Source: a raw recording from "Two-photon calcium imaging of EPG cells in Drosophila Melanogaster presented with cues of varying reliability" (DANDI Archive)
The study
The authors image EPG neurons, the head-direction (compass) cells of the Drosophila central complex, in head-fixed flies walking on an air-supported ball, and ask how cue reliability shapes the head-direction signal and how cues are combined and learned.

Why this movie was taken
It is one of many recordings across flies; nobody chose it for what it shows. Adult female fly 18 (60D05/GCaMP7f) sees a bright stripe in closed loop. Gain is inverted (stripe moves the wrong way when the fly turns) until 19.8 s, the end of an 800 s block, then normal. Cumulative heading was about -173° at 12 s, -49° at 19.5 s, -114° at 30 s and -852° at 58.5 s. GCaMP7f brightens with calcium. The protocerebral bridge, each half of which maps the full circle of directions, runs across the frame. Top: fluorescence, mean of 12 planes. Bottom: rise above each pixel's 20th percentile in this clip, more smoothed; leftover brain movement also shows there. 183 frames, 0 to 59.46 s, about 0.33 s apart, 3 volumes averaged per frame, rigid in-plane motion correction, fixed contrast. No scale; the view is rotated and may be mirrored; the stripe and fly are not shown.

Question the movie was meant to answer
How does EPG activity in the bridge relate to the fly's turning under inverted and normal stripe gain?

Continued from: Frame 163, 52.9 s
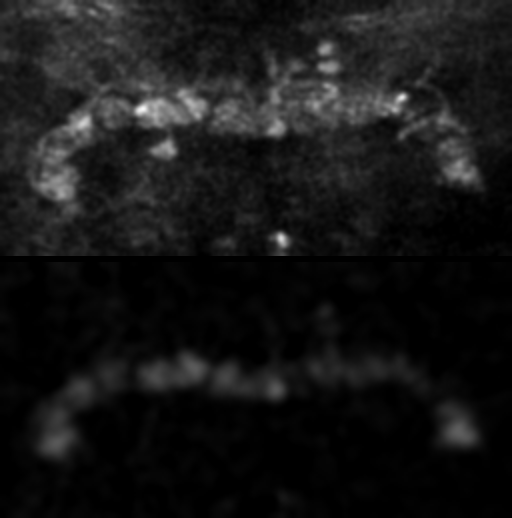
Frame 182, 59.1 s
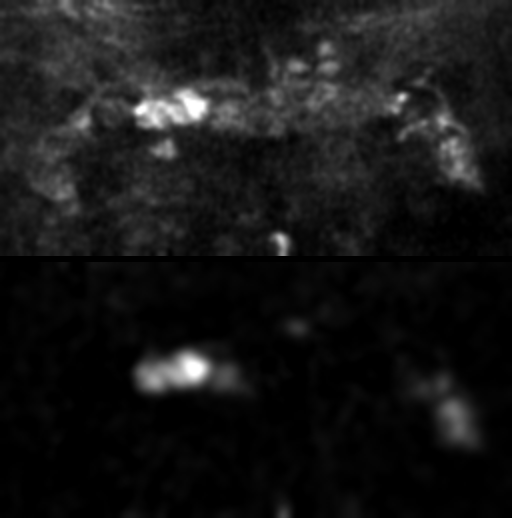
The compass stalls at the map's seam, then turns back and refocuses. By 53.9 s the sixth and seventh glomeruli lead while the bright half's outer end fades, so its activity at 52.9 s was probably mostly lingering calcium from the sweep. The fly is not turning then, which fits the stall. By 56.2 s EPG calcium rises at that end and the midline and falls at the other half's outer end, about a glomerulus onward, but the crossing fails, although the fly turned about 96° negative between 54 and 55.5 s. From 57.2 s both copies retreat, and by 59.1 s the fifth and sixth glomeruli are bright, with the outer end and midline silent. Recurrent excitation and shared inhibition probably rebuilt the peak. The fly turns only about 20° positive over this time, the right direction for PEN drive but less than the retreat of one to two glomeruli, so a visual correction or a favoured position may contribute.

The bump ends near its 31 s position. If all crossings ran onward, it made a little over two circuits, close to the fly's net −738° from 30 to 58.5 s. Oppositely signed turns thus appear to move the bump oppositely under both gains, favouring PEN drive, although the bump's mismatched step sizes and the retreats at 24 to 27 and 48 to 49 s leave room for visual influence.

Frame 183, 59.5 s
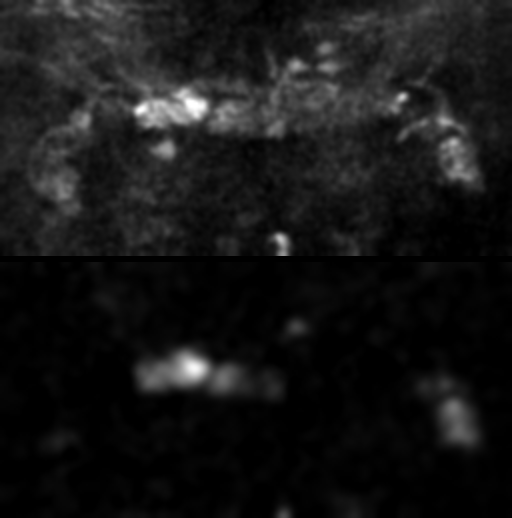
The compass bump ends its retreat with a slight lean onward, still centred on the same heading. In the brighter half, EPG neurons of the fifth glomerulus dim and those of the sixth weaken a little but still lead, while the seventh brightens. Faint calcium also appears at the midline and at that half's outer end, the next positions if the bump wraps. The other copy, already at its outer end, shifts only slightly further out.

The shift is perhaps a quarter to half a glomerulus within one averaging window, so it could be the start of renewed travel in the direction PEN drive predicts for negative turning, or only a wobble. A modest loosening of inhibition on the leading flank would look similar. Heading is not given after 58.5 s, so this step cannot be matched to a turn.

The PEN interpretation therefore still rests on the reversal before 19.8 s and the roughly two circuits afterward, and it remains an inference.

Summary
EPG neurons represent heading as one calcium bump, shown twice in the bridge. Recurrent excitation and shared inhibition are known to sustain it; PEN self-motion signals and ring-neuron visual input can move it. Here the two copies moved together. Under inverted gain, the bump held mid-half, shifted to the outer glomeruli at about 6 s, advanced until 12.4 s, then reversed through the map's seam and re-formed mid-half by 19.3 s. The fly turned negative until 12 s and then about 140° positive by 18 s. The switch caused no abrupt reset: the bump leaned onward, shifted back by 26.8 s, and held until 31 s apart from a brief lean at 28 to 29 s. It then alternated between outer and mid-half positions (32, 39, 45.7 and 53 s), with creeping advances, brief retreats and fast steps. If all crossings ran onward, it made a little over two circuits, close to the net −738° heading change. It weakened and broadened at 38 and 50 s, regained focus each time, and finished near its starting position.

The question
Largely, for this fly. Negative turns moved the bump onward and positive turns moved it back under both gains; bump displacement per degree turned was about 1.2 under inverted gain and about 1 after 30 s. This is the direction of self-motion, not of a bump locked to the stripe by a fixed map, which would have flipped at the switch. Flies differ: in five other recordings from the dataset, bump and heading kept this sign under normal gain, but under inverted gain the sign flipped clearly in three, as if following the stripe, weakly in one, and stayed in one. The match here is loose. The bump trails some turns by a second or more. It lost ground between 19.5 and 30 s, slipping back while the fly turned a net −65°, and retreated at 48 to 49 s without a recorded counter-turn. The step at 52.3 to 52.9 s far exceeded its turn, and its route is ambiguous. Heading is sampled every 1.5 s and stripe position is not shown, so visual correction or drift could explain these. Moreover, 800 s of inversion may have retrained visual synapses, so vision could have supported PEN drive.

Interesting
1. The bump repeatedly occupied two regions about half a ring apart (mid-half and outer glomeruli), spending little time between them. This could reflect favoured headings, uneven attractor wiring or a learned visual map. Several steps between them moved further or later than the turn, which favours preferred positions. Recurrence is clear, its cause uncertain. Dwell positions could be compared with heading, in darkness and across flies.

2. Old peaks partly recovered during some large shifts (7, 18.6 and 45.1–45.4 s), suggesting brief competition between headings. Confidence is low to moderate, because averaging, calcium decay and axial movement could contribute. Faster imaging with a calcium-independent reference, or voltage recording, would separate these; weakening Δ7 inhibition should prolong coexistence.

3. The bump lost focus at 37.9–39.2 and 49.7–50.3 s, then recovered. The first episode coincided with a fast turn (−117° in 1.5 s), of which the bump registered only about half; motion blur and calcium decay may explain much of it. The second came with a moderate positive turn of about 46°, so weakened inhibition, or a visual map learned under inversion opposing PEN drive after the switch, is more plausible there; the mechanism is a guess. Bump width could be compared with turning speed, walking speed, stripe position and time after the switch, with and without prior inversion.

